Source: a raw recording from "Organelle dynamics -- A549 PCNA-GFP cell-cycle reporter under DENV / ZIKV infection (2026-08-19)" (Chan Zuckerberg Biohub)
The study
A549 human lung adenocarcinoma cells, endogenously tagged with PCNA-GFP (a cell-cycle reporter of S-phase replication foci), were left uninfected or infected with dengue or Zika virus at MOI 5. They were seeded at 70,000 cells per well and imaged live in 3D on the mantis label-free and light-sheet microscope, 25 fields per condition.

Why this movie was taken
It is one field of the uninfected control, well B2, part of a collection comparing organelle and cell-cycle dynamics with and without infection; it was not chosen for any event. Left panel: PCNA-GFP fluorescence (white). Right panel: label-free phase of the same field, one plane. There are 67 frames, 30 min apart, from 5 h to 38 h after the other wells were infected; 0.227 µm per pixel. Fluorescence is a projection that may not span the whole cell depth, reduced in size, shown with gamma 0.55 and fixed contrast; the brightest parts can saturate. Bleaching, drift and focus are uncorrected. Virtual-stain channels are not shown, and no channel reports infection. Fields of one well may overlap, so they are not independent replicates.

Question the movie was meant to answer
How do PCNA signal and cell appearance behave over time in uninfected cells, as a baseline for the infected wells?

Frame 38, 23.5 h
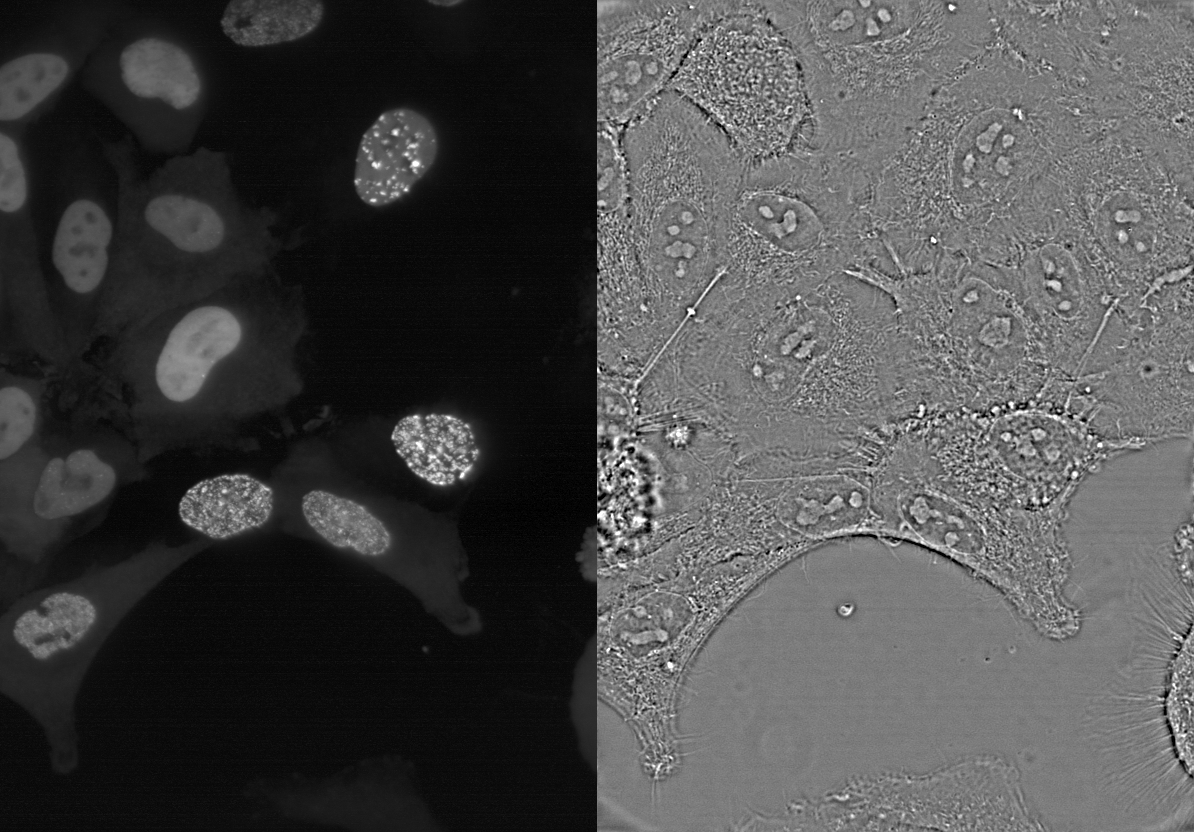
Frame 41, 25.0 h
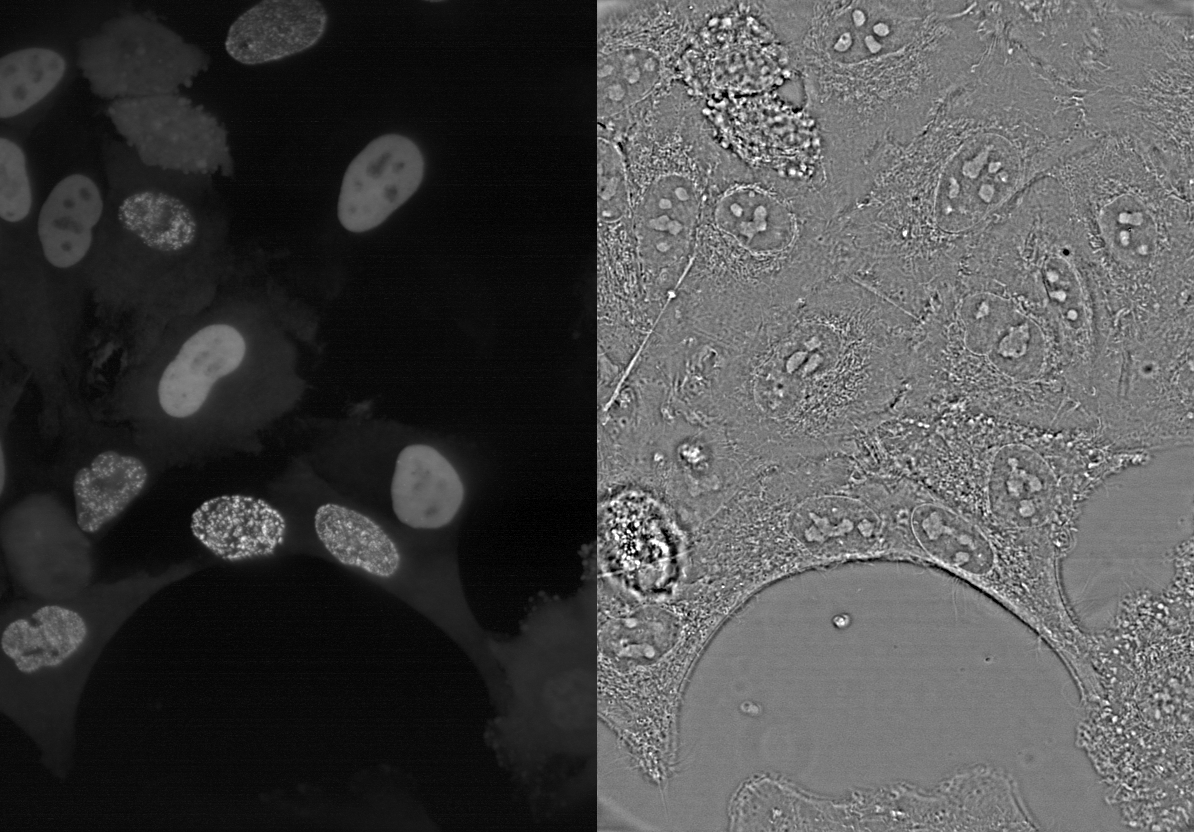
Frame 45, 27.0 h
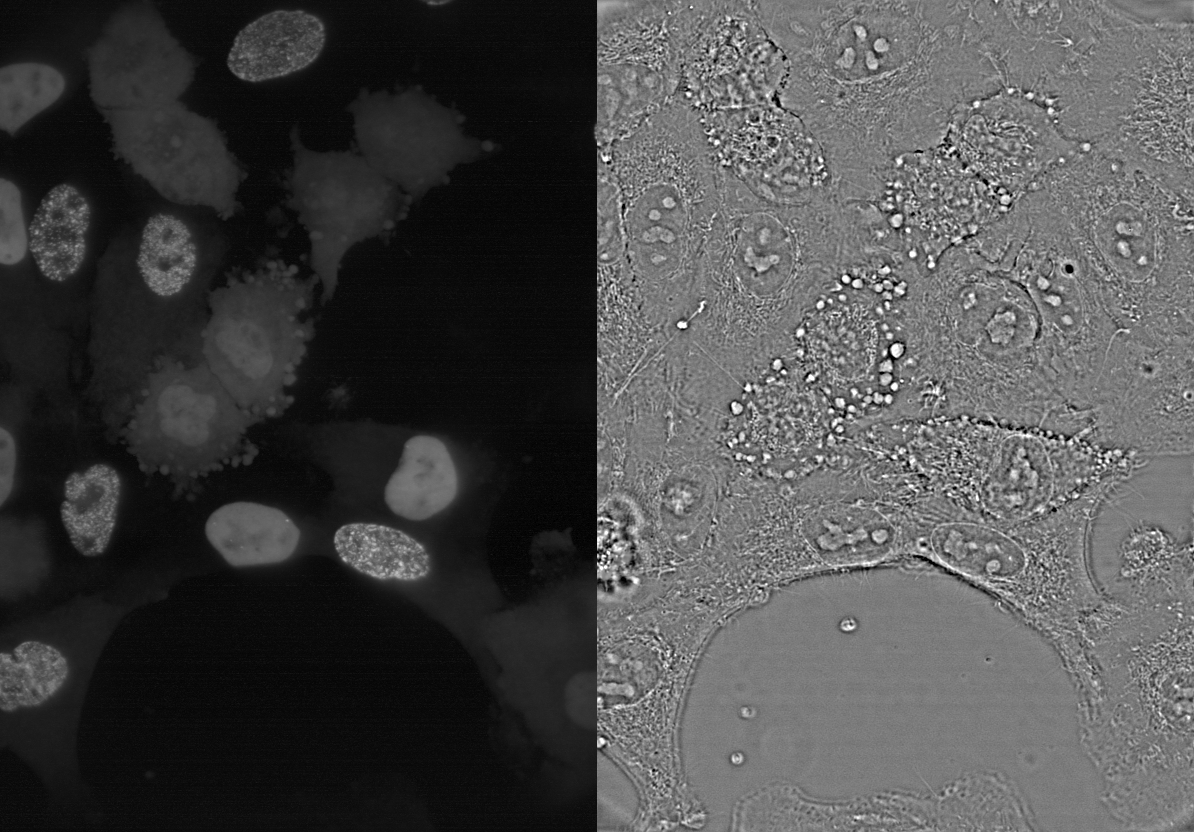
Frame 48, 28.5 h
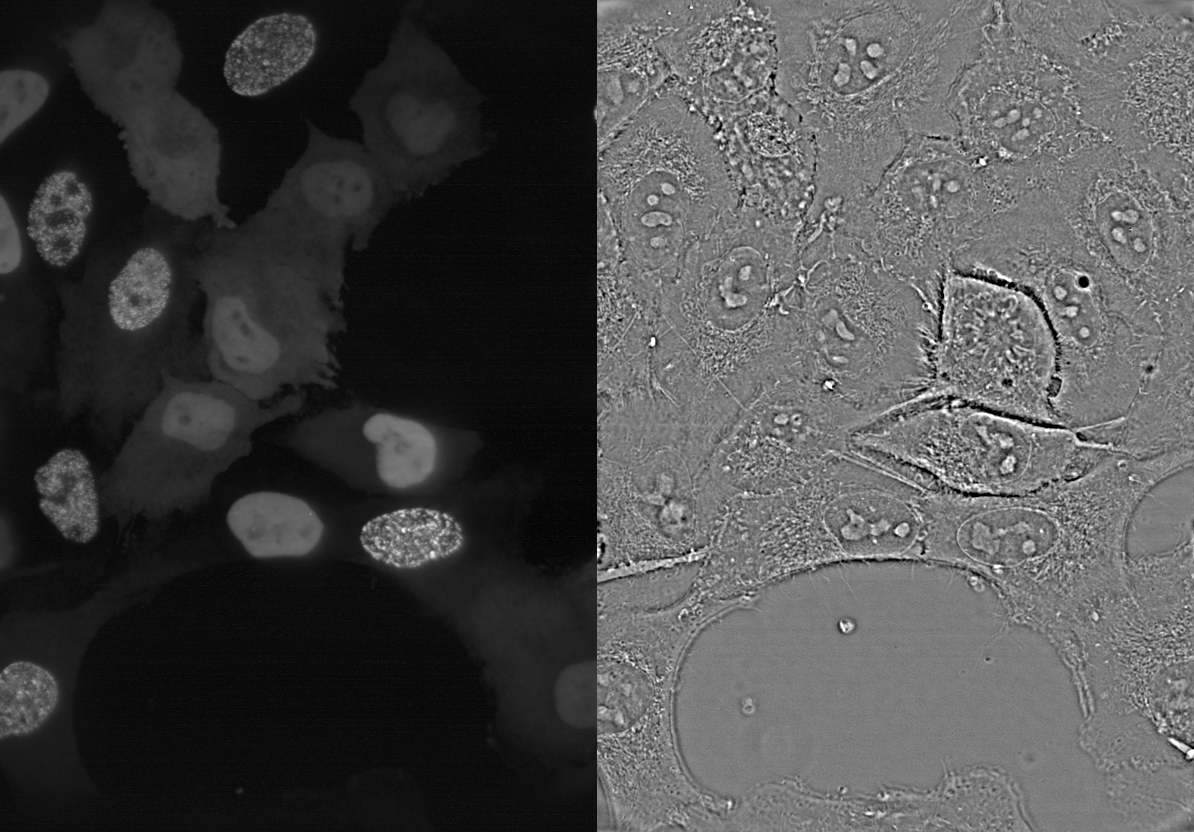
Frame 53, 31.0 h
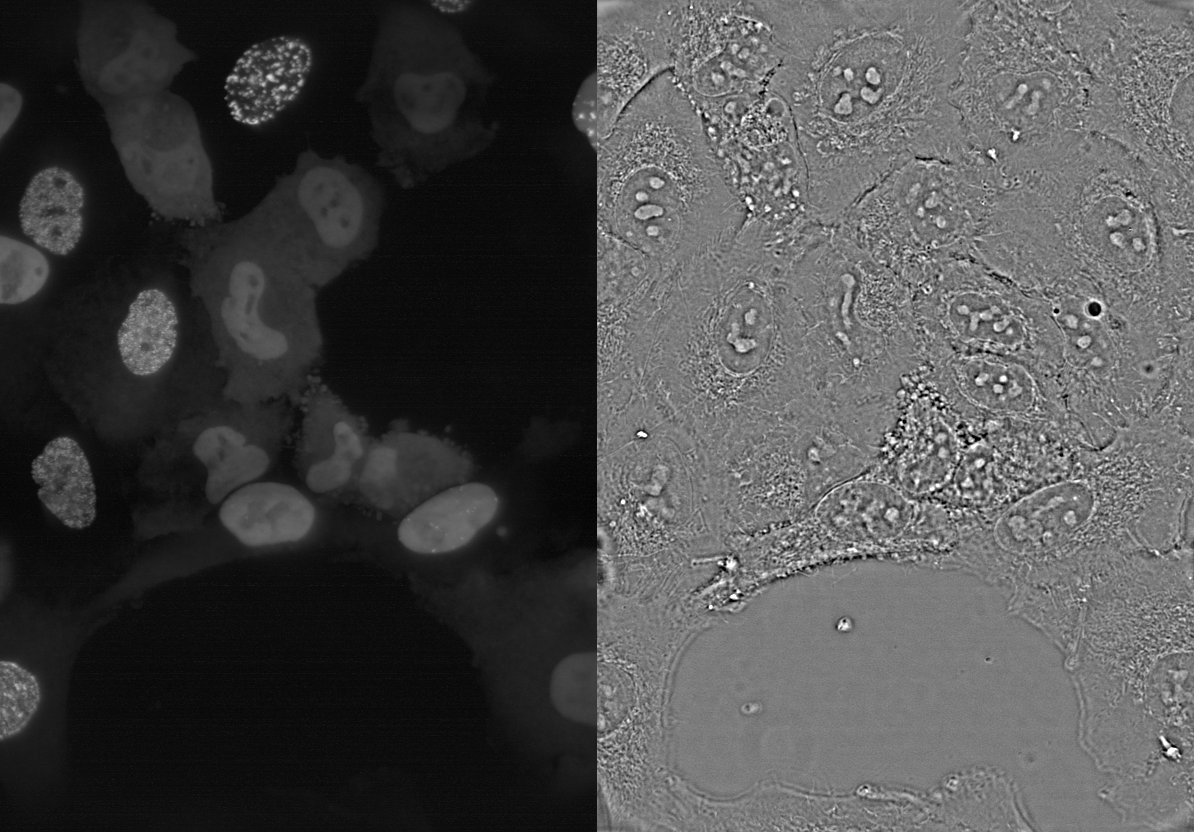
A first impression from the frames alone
One sister pair recovers very slowly from mitosis, with nuclear PCNA contrast delayed for hours and no S-phase entry by the end. Seen: other daughters show PCNA-enriched nuclei within about 0.5-1.5 h of cleavage and flatten quickly. This pair stays compact and granular or blebby in phase. Its PCNA is nearly uniform through about 29.5 h, and faint lobed nuclei appear only near 31 h. Neither shows foci at 38 h, so G1 is at least 13.5 h, against 7-12 h in nine other daughters. Their mother had one of the shortest G2 phases (about 2 h), and the notes record a possible micronucleus in the lower daughter. Inference: premature or faulty mitosis may have given poor envelope reassembly or import, followed by a p53/p21-type G1 delay (A549 is p53 wild type). Counter-evidence: another cell with a G2 near 2 h gave normal daughters, so short G2 alone is not enough. Cell thickness could also hide the nuclei.

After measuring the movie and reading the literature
Newborn sister cells slow to refill their nuclei
In an uninfected culture, one of six measured pairs of newly divided lung cancer cells took about 5 to 7 hours to concentrate the replication protein PCNA in their nuclei (four pairs took about an hour and another about 2 to 3 hours), and one of the slow cells ended with a misshapen nucleus plus a small extra nucleus-like body.

When a cell divides, its nuclear envelope dissolves and PCNA spreads through the cell; each daughter then rebuilds a nucleus and concentrates PCNA again. The decisive tests of why this might fail (full z-stack, DNA, lamin, NLS or p21 signals) were not available, so cause and mechanism are untested.

What was seen: one of six measured pairs in this field recovered very slowly. Its mother lost late-S foci at about 22.0 h and was in bipolar anaphase at 24.0 h. Using the brightest cytoplasm in the same cell as reference, the upper daughter read 0.93 at 2 h, 1.21 at 5.5 h and 1.51 at 7 h, and the lower 1.64 at 7 h. Eight daughters of four other pairs read 1.32-3.12 by 0.75-1.25 h, seven of them at least 1.76. Random points inside the slow pair give the same early ring ratio as the chosen points, so no PCNA-rich nucleus was detectable then.

What went against it: the automatic ring ratio is not nucleus-specific, because cytoplasm points in comparators also score high, and the groups separate only until about 3 h. A further pair in the same field needed about 2-3 h, so the first reader's contrast with all others is too sharp and a continuum is likely. Faint nuclei appear in the slow pair by 28-29 h, earlier than stated, and projected area does not show compaction.

The lower daughter ends with a lobed nucleus and a separate ring-like PCNA body, suggesting an imperfect division or reassembly. Yet lobed nuclei in other pairs filled promptly.

The projection could have produced part of this, since thick cytoplasm can hide a nucleus. Projected brightness within the normal range and nuclei seen in phase before clear PCNA contrast argue against it without excluding it.

Two neighbouring pairs in one of four other uninfected fields look similar. The Zika pair looked similar, but its measured cell did not confirm low contrast. The total number of divisions was not counted, so no frequency is claimed.

G1 arrest is not shown: neither daughter entered S by 14 h, but comparators run to about 12 h by eye. Short G2 as cause, and p53/p21, remain untested.

No paper accompanies the record. The nearest opened work shows that trailing chromatids in flies delay nuclear NLS accumulation and prolong cortical blebbing. What remains new is a spontaneous, hours-long human example of unknown cause.

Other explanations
1. Thickness or projection masking (about 30%). The raw data were projected, perhaps not over the full depth, so thick cytoplasm above and below a nucleus could dilute or hide it. For: A is granular and blebby; F looks thick and spindle-shaped before its nuclei appear. Against: A's projected cytoplasm (about 900-1300) is within the comparator range (about 400-1650), but brightness is not height. Could produce part or all of the delay; needs the z-stack.
2. Slow re-spreading in a crowded or poorly attached position, with nuclear flattening and contrast following (about 10%). For: F becomes visible as it spreads; the 0135 cells are clustered. Against: A's projected area is ordinary.
3. Normal low-PCNA G1 or quiescence (under 5%): PCNA is present but not concentrated.
4. Focus, bleaching, saturation, gamma or frame faults (under 3%): neighbours are sharp in the same frames; values were computed after inverting gamma; no saturation in this pair. Gamma and the black point still make exact ratios approximate.
5. Phototoxicity or culture stress: not testable, compatible with the main explanation.

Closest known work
Nearest opened: PMC5569077 (passages read). In fly neuroblasts, trailing chromatids delay nuclear envelope reassembly and GFP-NLS accumulation and prolong cortical myosin with blebbing. Same: late nuclear accumulation with a blebby cortex after mitosis. Differs: organism, shorter timing (movies timed in minutes), induced chromatids. Left as new: an hours-long, spontaneous example in unperturbed human A549 cells seen through PCNA, with cause unknown.

PMC11379398 (passages read): fly nuclear-reassembly defects cause DNA damage, apoptosis and a p53-dependent checkpoint. Same: possible link of faulty nuclei to cell-cycle delay. Differs: depletion, tissue, no PCNA kinetics.

PMC5464964 (passages read): endogenous PCNA reporter; low nuclear PCNA for the first 8-10 h after mitosis and variable G1. Same: baseline behaviour. Differs: no slow-recovery pair in the passages read.

Not opened, abstracts only: PMC5814256 (lagging chromatin fails to recruit pore proteins), PMC7289584 (envelope assembly and segregation), PMC12316910 and PMC11821534 (p53-dependent G1 arrest after G2 damage or long mitosis; mitosis was not long here).

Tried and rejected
Ring ratio as an absolute N/C measure: rejected, since comparator cytoplasm sham points score up to 2.56. It is kept only as a relative early comparison, backed by same-cell points. Mean same-cell ratios: rejected because some cytoplasm points fell on background. Pair F and Zika measurements: F points partly missed the nucleus; Zika did not confirm low contrast. Projected area as compaction: masks leak, no difference. Integrated PCNA: A about 1.5-2.2e7 against 1.70-1.78e7 in the mother's G2 nucleus, roughly conserved but mask-dependent. Automatic foci score failed in late S. Early bright spots in the lower daughter cannot be told from blebs or vesicles. An infection effect cannot be asked from one Zika field.

